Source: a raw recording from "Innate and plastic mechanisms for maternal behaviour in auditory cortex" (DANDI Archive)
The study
The authors imaged calcium in excitatory or inhibitory neurons of the auditory cortex of female mice while playing pure tones, recorded pup distress calls, and calls morphed to be faster or slower. They ask how much of the cortex's sensitivity to pup calls is innate, and how experience with pups and oxytocin shape it.

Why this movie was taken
It is one of many recordings made to compare sound responses across animals and stages of pup experience. This C57BL/6 virgin female was co-housed with a mother and litter while slowed pup calls were played, and was imaged 24 h after she first retrieved pups. Pure tones in half-octave steps were played; their times are not stored. One grey panel shows in vivo two-photon imaging of a calcium indicator (type not recorded) in excitatory neurons; a cell brightens as calcium rises with firing. There are 230 frames, about 0.26 s apart, over 58.62 s, cut from raw frames 107-340 of 910. Each is a 5-frame (1.3 s) running mean, lightly smoothed, so brief events are blurred in time. Contrast is fixed; motion and bleaching are uncorrected; fine flicker is photon noise. The scale is not recorded, and the picture may be rotated or mirrored.

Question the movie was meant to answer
Do excitatory neurons in this field change in brightness while tones are played, and if so which ones, when and for how long?

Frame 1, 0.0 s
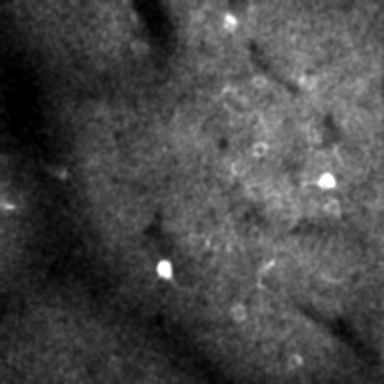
Excitatory neurons of the auditory cortex, probably in layer 2/3, are at work here in a living mouse. Tone-driven input from the thalamus and neighbouring cortex depolarises them, each action potential opens voltage-gated calcium channels, and calcium binding brightens the indicator. In auditory cortex generally, only a minority of cells answer a given tone, often unreliably, so the test is whether particular neurons brighten briefly and repeatedly. The wider study asks whether living with pups and learning to retrieve them changes such responses.

At this moment most identifiable neurons are dim rings, because the indicator fills the cytoplasm and is kept out of the nucleus; this suggests healthy cells with low calcium. The haze between them is neuropil, the pooled signal of fine dendrites and axons. Two somata are saturated and filled through the nucleus, each with a thin process, and a third is bright but smaller. They could be firing, chronically high in calcium or heavily loaded with indicator. Heavy expression alone is unlikely: in another recording of this same field, made while pup calls played, all three are dim or unseen most of the time. High calcium, or a slightly different depth, fits better. A short, branched bright process is probably a dendrite crossing the plane. Blood vessels carry no indicator and absorb light, leaving the broad dark bands and narrower dark gaps where activity cannot be read.

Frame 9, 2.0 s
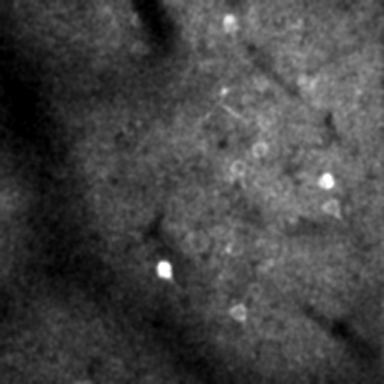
The cortex has probably shifted in depth by a few micrometres, so the plane now cuts many of the same neurons at a different level. A head-fixed animal's movement or breathing, or slow tissue drift, could do this. Calcium cannot explain the whole pattern: the branched dendrite fades over about two seconds, the rightmost saturated soma loses its process, a ring-shaped cell near the lower edge disappears, and fine processes and other rings come into view. Vessel gaps, which carry no indicator, also change outline.

Two neurons, one beside the rightmost saturated soma and one in the lower centre, become clearer and more angular, as expected when a plane passes through a pyramidal cell body. The lower one also brightens slightly, but its changing shape makes a tone response unproven. The two saturated somata stay bright, which fits heavy expression or chronically high calcium, although clipping could hide modest changes. Earlier I said change over time would separate these options; it can do so only while the plane holds still.

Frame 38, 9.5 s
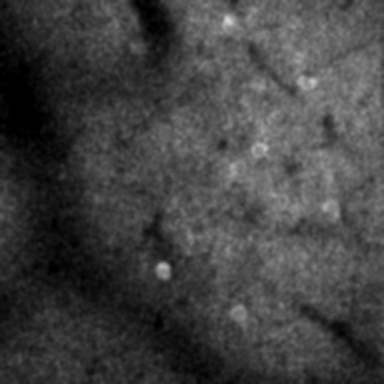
One neuron gives the first candidate calcium transient: the lower-left cell of the two neighbouring rings in the centre brightens from 4.4 s, peaks at about twice its resting ring by 5.4 s and is back to rest by about 7.5 s. Its nucleus stays darker than its rim and its neighbour barely brightens, as expected if this cell fired a short burst. The neighbour's ring and the vessel gaps hold their place meanwhile, so a large change of depth is not the cause. However, the three brightest somata also dim to 3.8 s and rebound by about 5 s, so either shared input or a small shared wobble of the tissue may contribute. No tone can be assigned.

Those three somata then decline unevenly over several seconds. The rightmost rebounds again near 8 s before it becomes hard to trace at 9.5 s, and the vessel-side soma drops mostly between 5.6 and 6.9 s yet stays filled. Calcium falling after prolonged firing would do this, and a quiet cell's resting glow can be lost in the neuropil. A plane near the edge of these somata remains possible, but nearby rings do not fade with them.

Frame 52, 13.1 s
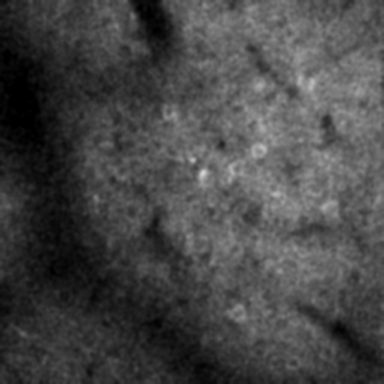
Three bright excitatory neurons fall silent or leave the plane while the resting neurons around them stay in view. The filled soma beside the wide lower vessel drops by 10.0 s, holds a low level to about 11.5 s and is almost lost by 13.1 s; the bright cell near the upper edge and the rightmost soma are gone by about 12 s. Falling calcium in cells whose resting glow is weak would do this. A small depth change is the rival, but the central pair, the far-right ring and the vessel gaps keep their brightness and place, and in other work somata about 10 µm wide change little when displaced by a few micrometres (PMC7318612).

The lower-left ring of the central pair is clear from 10.0 to 12.5 s with a dark nucleus, at only its resting brightness, so this is not a second rise.

By 13.1 s a compact bright body, a smaller spot and a thin process appear to the pair's left; only the small spot was faintly visible at 12.5 s. They could be a neuron and dendrite filling with calcium during firing, or structures brought in by a small shift, because another ring comes into view toward the upper vessel at the same time. Whether the body decays in place should help decide.

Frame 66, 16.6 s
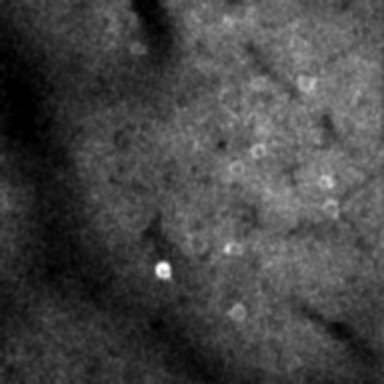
Four excitatory structures now give candidates for a calcium rise. The compact body peaks near 13.6 s and decays in place to nothing by about 15 s, a rise and fall that suits a short burst; its small spot fades first, by about 13.8 s. A soma beside the wide lower vessel, the one that faded earlier, is back by 14.3 s, holds a moderate level to 15.1 s, then climbs steeply by 16.1 s in nearly the same outline, as a second, stronger bout of firing would give. Two more neurons, one small cell in the lower centre and one just above the ring on the far right, emerge around 16.1 s and are brighter at 16.6 s, while the central pair barely changes.

The steadiness of the central pair, the far-right ring and the vessel gaps argues against a large depth shift. A small one is not excluded: the ring toward the upper vessel disappears soon after the spot, and a dendrite-like process beside the central pair vanishes between 15.4 and 16.1 s. The return of the vessel-side soma in its old place and outline shows that its earlier loss was reversible, as calcium changes are, though a plane moving back would also restore it.

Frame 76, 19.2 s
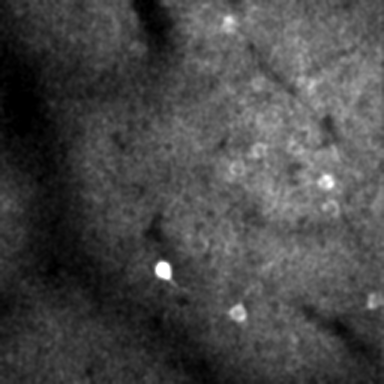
Several excitatory neurons rise together within about half a second, and the angular soma in the lower centre gives the clearest candidate for a short burst. It stays a dim ring to 17.9 s, then climbs from 18.2 s and nearly doubles by 19.2 s in the same outline. It lies below the small lower-centre cell I proposed at 16.6 s, which shrinks to a spot by 17.9 s and does not return.

The soma beside the wide lower vessel and the neuron above the far-right ring both dim until about 17.9 s and brighten from 18.4 s, the former regaining its thin process. The cell near the upper edge returns, and a neuron at the right edge, next to the lower-right vessel, appears by 18.4 s. Shared input, from a tone or from the local network, could make such a group fire together. The ring below the far-right neuron and the central pair barely brighten, as expected if only some cells are recruited.

A thin branch in the dark vessel pattern at upper right also becomes visible, which calcium cannot explain, so the tissue probably moved slightly in depth as well. The larger vessels keep their outlines, so that movement is small, but it may add to the joint rise. Without tone times, none of these cells can be called tone-driven.

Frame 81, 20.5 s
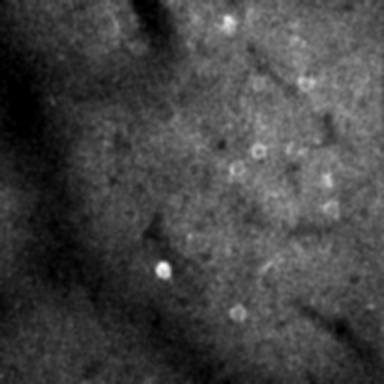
The group that rose together now falls, as calcium clearance would give. The lower-centre soma dims within its angular outline from 19.2 s and is close to its resting ring by 20.5 s. The neuron above the far-right ring dims to about half and narrows from a filled disc to a thin sliver, and the neuron at the right edge shrinks to a speck. The soma beside the wide lower vessel loses its process and falls below saturation. Falling calcium should dim a soma within its own outline, so the narrowing suggests that a small depth shift is mixed in for that cell.

The ring below the far-right neuron changes from an open ring to a filled, angular profile at much the same brightness, as a cut slightly away from the nuclear centre would give. Meanwhile a short dendrite-like process emerges from 19.5 s and persists, and the upper ring of the central pair sharpens around a dark nucleus. Calcium in the dendrite could brighten that process. Firing in the lower-centre soma is now the best supported, because its rise and fall both keep its shape. No tone response is established.

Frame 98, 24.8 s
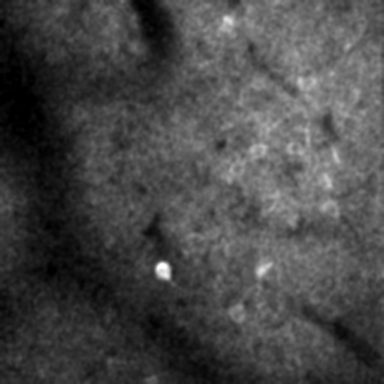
One excitatory neuron now gives the strongest candidate for a calcium transient. The short process that emerged at 19.5 s brightens in place by 21.2 s and saturates by 22.0 s. Fine branches light up at both of its ends, so it is probably a thick dendrite or the edge of a soma rather than an isolated neurite. A burst of firing that carries spikes back into the dendrites, opening calcium channels there, would do this. It stays saturated to 23.3 s, then dims by 24.1 s within nearly the same outline while the branches fade, as calcium clearance predicts. The upper central ring and the vessel-side soma barely change meanwhile, and the lower-centre soma beside its branches stays a dim ring, so the process belongs to a different cell or is firing independently of it.

Steady neighbours and vessel gaps make focus a weak rival, although a faint ring appears toward the wide vessel by 21.2 s and the lower central ring loses clarity. By 24.8 s a ring and processes near the upper-right vessels come back into view, in the place where that ring was faintly visible at 19-20 s; they could be active or brought in by a small shift, so the last dimming is less certain. Without tone times, this could be a tone response or spontaneous firing.

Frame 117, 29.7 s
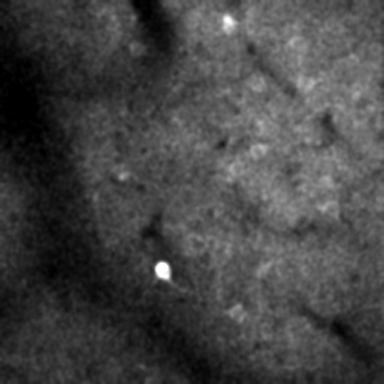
One excitatory neuron bordering the wide left-hand vessel gives a new candidate calcium transient. Its soma is not distinguishable through 27.1 s, emerges faintly by 28.2 s, peaks at about 28.9 s and shrinks to a small spot in place by 29.7 s, while the vessel gaps hold still. A fast rise and a fall over about a second suit a brief burst of firing. That fall is not too quick for calcium: in visual cortex, half-decay times of about 0.14 to 0.5 s were measured with different GCaMP6 versions (PMC4177405), though the indicator here is unrecorded. A brief pass through the plane remains possible.

The short process that saturated earlier keeps fading in place, mostly by 26.4 s, and remains as a faint streak, as a calcium decay with a long tail would. The ring and processes near the upper-right vessels peak around 25.5 s and are gone by 27.1 s. They looked similar at 19.2 s, yet the lower-centre soma is now an ordinary dim ring, about half as bright as then. That favours a real calcium rise in it at 19.2 s over a change of plane.

The vessel-side soma brightens and its process lengthens by 29.7 s, and the cell near the upper edge is brighter from 25.6 s. Both could be firing or better centred. No tone response is established.

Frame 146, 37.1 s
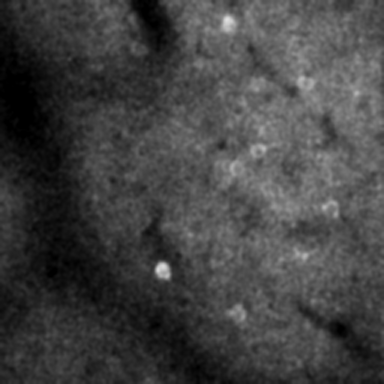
One excitatory neuron in the lower centre now gives the most convincing candidate for a burst of firing. It stays a dim ring through 33.3 s, more than doubles within half a second, saturates and fills by about 34.3 s with a process, probably a dendrite, lit toward the central cells, then fades more slowly: about half by 35.3 s, and a dim ring again by 37.1 s. A fast rise and slow fall in place is what spikes and calcium clearance predict, and the far-right ring, central pair and vessel gaps barely change. The same soma also rose at 19.2 s, so it is repeatedly active.

A right-edge neuron next to the lower-right vessel rises in the same half second, peaks near 34.6 s and fades by 37.1 s. It also accompanied the lower-centre rise at 19.2 s, so the two may share input. The neuron above the far-right ring rises earlier: faint at 31.0 s, bright at 32.3 s, still bright at 33.3 s and gone by 34.6 s. This revives it as a candidate. Different cells peaking in turn could reflect different tone preferences or spontaneous firing; without tone times neither is established.

A branched body emerges between the right-edge neuron and the far-right ring, and the vessel-side soma loses its process and falls below saturation. Either could be calcium or a small shift.

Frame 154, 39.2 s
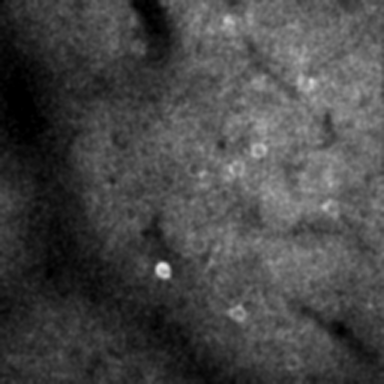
No bright excitatory neuron shows a convincing new calcium transient here; the field mostly rests. The lower-centre neuron, my best candidate for a burst, stays a modest ring with a sharp, angular outline, as expected once its calcium is back at baseline. The upper central neuron becomes a complete ring around a dark nucleus by 38.9 s, and a faint ring appears near the lower edge, while the branched body below the far-right ring is lost by about 37.9 s. A thin oblique process emerges from 38.4 s. These could be small changes in depth or weak activity.

The compact body to the left of the central pair, last seen at 13-14 s, reappears weakly in its old place from about 38.4 s. A cell that brightens again in the same spot is either briefly active or briefly in plane; this is too faint to tell.

The vessel-side soma now has a brighter rim around a slightly dimmer centre, so heavy indicator filling its nucleus is not the whole reason for its earlier filled look. The cell near the upper edge dims gradually, which could be calcium clearance or a small shift.

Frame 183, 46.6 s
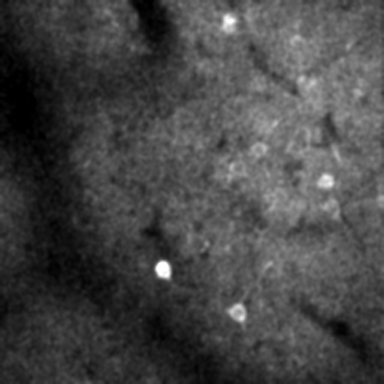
Several excitatory neurons brighten together near the end of this interval. The neuron above the far-right ring is faint at 40.4 s, hard to trace at 44.0 s, bright by 45.3 s and saturates around 46 s. The vessel-side soma recovers with it. The lower-centre soma changes little until 45.3 s, then brightens by 46.6 s, mostly around its rim, as a thin oblique process, probably its dendrite, comes into view. A burst of spikes could load soma and dendrite with calcium like this. The far end of that process overlies the branched process that saturated at 22 s, so only the half next to the soma can be assigned to it.

The thin dark vessel branch at upper right and the ring near it reappear, much as at 19 s and, for the ring, at about 25 s, so the plane may be slightly shifted. Depth alone does not explain the lower-centre rise, because at 25 s that soma was an ordinary dim ring.

Earlier, a short process beside the upper vessel flashes from 39.7 s, peaks at 40.4-41 s and fades by 43.0 s. The right-edge neuron next to the lower-right vessel rises with it at 40 s while the lower-centre soma barely changes, so those two neurons do not always rise together. The vessel-side soma saturates by 40.4 s, dims sharply at 44.0 s and recovers by 45.3 s; this could be calcium or focus. No tone can be assigned.

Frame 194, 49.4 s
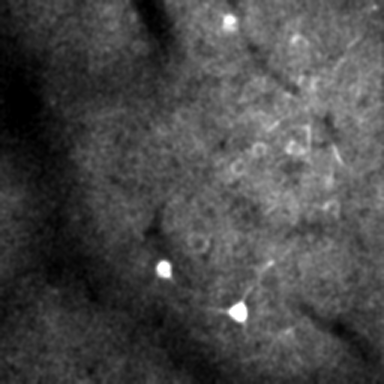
The lower-centre excitatory neuron gives its strongest candidate yet for a burst of firing. Its first rise peaks near 47 s and has decayed by about half by 48.1 s; a second then starts at 48.4 s, when it is a ring with a dark nucleus, brightens sharply by 48.9 s and saturates by 49.4 s in nearly the same angular outline. Its oblique dendrite brightens and a second process emerges on the vessel side. Spikes that open calcium channels in soma and dendrites would do this, and the central pair barely brightens. The neuron above the far-right ring is almost gone by 48.1 s and the right-edge neuron next to the lower-right vessel is almost absent, so the lower-centre rise does not need either.

The vessel-side soma dims to 48.1 s and recovers by 49.4 s. A ring, a compact body and straight processes near the right-hand vessels also return by 48.9 s. They are not new: the same ring and processes were in view at about 25 s. This is therefore nearly the same scene, with the lower-centre soma several times brighter now than its dim ring then. Some small change in centring may add to the rise, but calcium is the likelier main cause. Whether it decays in place will help; no tone can be assigned.

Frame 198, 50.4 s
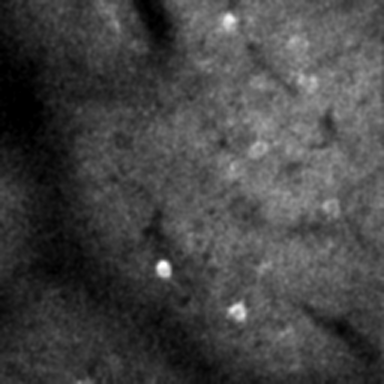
The lower-centre excitatory neuron decays in place, as a burst of firing followed by calcium clearance predicts. Its soma is saturated at 49.4 s, shows a dim nucleus inside a bright rim by 49.9 s, and is a fainter ring of nearly the same angular outline by 50.4 s, still about twice as bright as its resting ring. The dendrite next to the soma and the vessel-side process are almost gone by 49.9 s; thin dendrites can clear calcium faster than a soma, but they also leave a thin plane sooner.

The timing is not a clean test. The ring toward the wide lower vessel, the straight process and the process beside the right-hand vessel fade over the same second, and the lower central ring breaks up. Either a group of cells and processes was active together and is clearing calcium, or a small shift is removing part of the group. Similar structures near the right-hand vessels came and went around 25 s without any change in the lower-centre soma, so a shift that removes them need not dim it. Firing is therefore the likelier cause of its rise and fall, though its exact size and duration are uncertain and no tone can be assigned.

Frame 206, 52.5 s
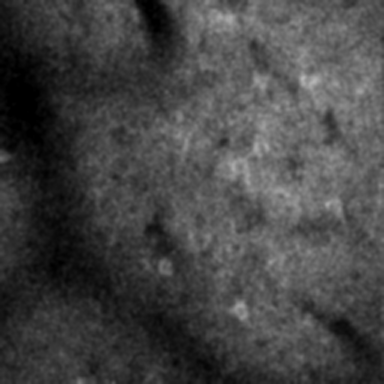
The three brightest excitatory neurons fade together, so the plane is probably slipping in depth again rather than three cells clearing calcium in step; the tissue also shifts sideways slightly from about 50.7 s. The vessel-side soma falls from near saturation at 50.7 s to a faint ring around a darker nucleus by 52.5 s, the lower-centre neuron keeps dimming and becomes a smaller ring, and the cell near the upper edge dissolves into haze by about 52.2 s. Meanwhile the lower cell of the central pair emerges as a broader ring, its upper partner breaks up after 51.5 s, and a spot appears beyond the wide left-hand vessel. The running mean could also stretch an abrupt shift into this smooth decay.

The vessel-side soma keeps its position and a ring this time, unlike at 13.1 s, so some calcium decline within it is possible. Its faint ring further weakens heavy expression alone as the cause of its filled look. The lower-centre cell had already lost about a third of its brightness by 50.4 s, before this shift, and now settles at its usual resting level; only the tail of its decay is confounded by the movement.

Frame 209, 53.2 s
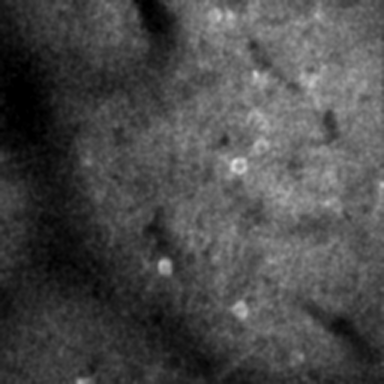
The lower neuron of the central pair gives a new candidate for firing, but the plane has probably moved to a better cut at the same time. Its broad, faint profile becomes a compact, bright ring around a dark nucleus by 52.7 s, while its upper partner dims to its faintest and the lower-centre soma is at rest. A burst of spikes could do this. However, the running mean should keep climbing as calcium persists; a sudden step followed by little change to 53.2 s fits one or two very bright raw frames, perhaps a momentary pass through focus. Opposite changes in two adjacent cells while the tissue is displaced sideways point the same way.

The wider field then changes in both directions. The vessel-side and lower-centre somata brighten and fill, and two profiles near the upper edge sharpen. A right-edge neuron level with the far-right cells, not the one seen near the lower-right vessel at 18-19 s, appears with an oblique process, while the far-right ring breaks up and the spot beyond the wide left-hand vessel vanishes. The vessel-side soma's rapid recovery with the others weakens the calcium decline I allowed at 52.5 s. No tone response is established.

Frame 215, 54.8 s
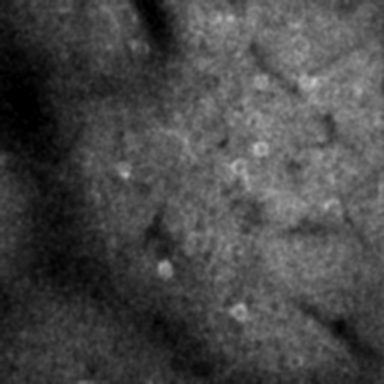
The lower neuron of the central pair probably did not fire a sustained burst. Its ring stays bright to 53.8 s, then drops abruptly by 54.0 s, about 1.3 s after its equally abrupt rise. That matches the averaging window, so one very bright raw frame could explain the whole episode, as I suspected. Calcium clearance should leave a tail, so a momentary pass through focus is more likely. The ring then breaks up beside a short process.

Its upper partner gradually becomes a brighter, complete ring around a dark nucleus, which fits the tissue returning from its sideways shift. A soma near the wide left-hand vessel emerges at 53.8 s, is bright by 54.3 s and is already fading by 54.8 s. It lies in nearly the same place as the soma that flashed at 28.9 s, so one neuron may have fired two brief bursts about 25 s apart. The right-edge neuron fades and a thin dark upper-right vessel branch returns by 54.5 s, so the depth is still shifting and this second event is less secure than the first. The vessel-side soma peaks near 54.0 s, then dims. No tone response is established.

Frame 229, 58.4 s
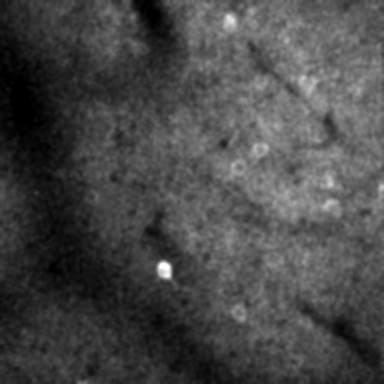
The excitatory neurons that brighten together at the end are probably being carried back into the imaging plane, as the tissue recovers from the shift that began at about 50.7 s, though renewed firing could add to it. The vessel-side soma fades from 54.8 s to a faint ring by 56.1 s, is almost lost at 57.1 s, then fills by 57.9 s and saturates with its thin process by 58.4 s. The cell near the upper edge, the neuron above the far-right ring and a right-edge neuron level with it emerge over that last second. The first two also returned together around 18-19 s; the right-edge neuron is a different cell from the one seen then. Shared drive from a tone could recruit several cells, but the dark vessel gap below the far-right ring also fades, which calcium cannot explain.

The soma near the wide left-hand vessel is lost by about 55.3 s, within a second of its peak. That is compatible with calcium clearance after a brief burst, but the concurrent shift could do the same. The lower-centre neuron stays near rest without joining the late rise, and the central pair mainly changes outline. Individual neurons probably fired during this recording, but no tone response or its duration can be established.

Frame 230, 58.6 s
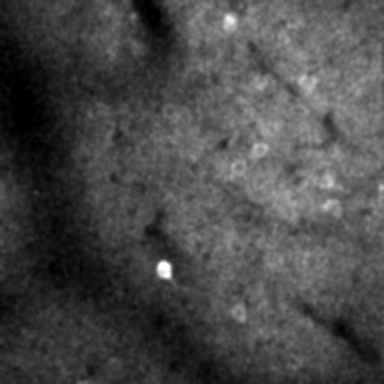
No excitatory neuron visibly changes its calcium over this last quarter-second. The vessel-side soma stays saturated, the cell near the upper edge and the neuron above the far-right ring hold their brightness, and the central pair remain rings around dark nuclei, as expected of healthy cells near resting calcium. The right-edge neuron looks slightly smaller and the lower-centre ring a little less distinct, but these differences are no larger than the flicker between neighbouring frames.

This stability says little about how long any calcium rise lasts, because neighbouring running means share four of their five raw frames. The recording also ends before the returning cells could fade, so calcium clearance in place cannot be tested against another slip in depth. A shared return into the plane remains the likelier reason for their brightness, and no neuron here can be called tone-responsive or unresponsive.

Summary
In auditory cortex, excitatory neurons convert synaptic input into spikes. Spikes open calcium channels, and the indicator brightens until calcium is cleared. Most neurons here remain dim rings around dark nuclei, consistent with low calcium. Against that background, a minority of somata and processes rise and fall.

The best candidates for firing are the lower-centre soma, which rises at 18-20, 33.5-37 and twice between 46 and 51 s, and a branched process at 21-24 s, which brightens with its fine branches and fades in place. Both rise fast, fall more slowly and keep their outlines. A soma near the left-hand vessel flashes at 28-30 s and probably again at 54 s.

Until about 50 s the resting rings and larger vessels keep their place and brightness, so large depth movement is unlikely, although thin vessel branches that come and go show a small wobble. From about 50.7 s the tissue does shift, and changes after that are hard to read. Three bright somata (vessel-side, upper-edge and above the far-right ring) tend to rise and dim together, from shared activity or from this wobble.

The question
Yes for brightness changes, not at all for tone responses. The lower-centre soma nearly doubles at 18.2-19.2 s and is near rest by 20.5 s; jumps from 33.5 s, peaks at 34.3 s and is at rest by 37 s; then peaks near 47 s and again, saturated, at 49.1-49.4 s, still about twice rest at 50.4 s. The branched process saturates at 22.0-23.3 s and fades mostly by 26.4 s. The lower central ring doubles at 4.4-7 s; its second brightening, at 52.7-53.8 s, is probably focus. The neuron above the far-right ring is saturated at first and bright again near 19, 32 and 46 s. These times include 1.3 s of averaging. Tone times are not stored, and burst onsets show no spacing regular enough to recover them, so no neuron can be called tone-responsive.

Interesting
1. Scenes at about 25 and 49 s look alike near the right-hand vessels, yet the lower-centre soma is a dim ring in the first and saturated in the second. This favours calcium over depth; confidence is moderate. In another recording of this field, during pup calls, the same soma also jumps from a ring to saturation. Aligning repeats to tone times would show whether sound drives it.

2. The vessel-side soma is bright through most of this recording but dim most of the time in the other one, where it shows brief rises with slow decays. Heavy expression alone cannot explain that. Its calcium probably changes, perhaps with a small depth difference; confidence is low to moderate. Volumetric imaging with a calcium-independent second label would separate these.

3. The soma and nearby dendrite brighten together in the lower centre at 49.4 s, perhaps through back-propagating spikes. The far half of that process overlies the branched process of 22 s, which brightens without the soma and so probably belongs to another cell. Confidence is moderate to low; simultaneous patch recording or a structural volume would test it.

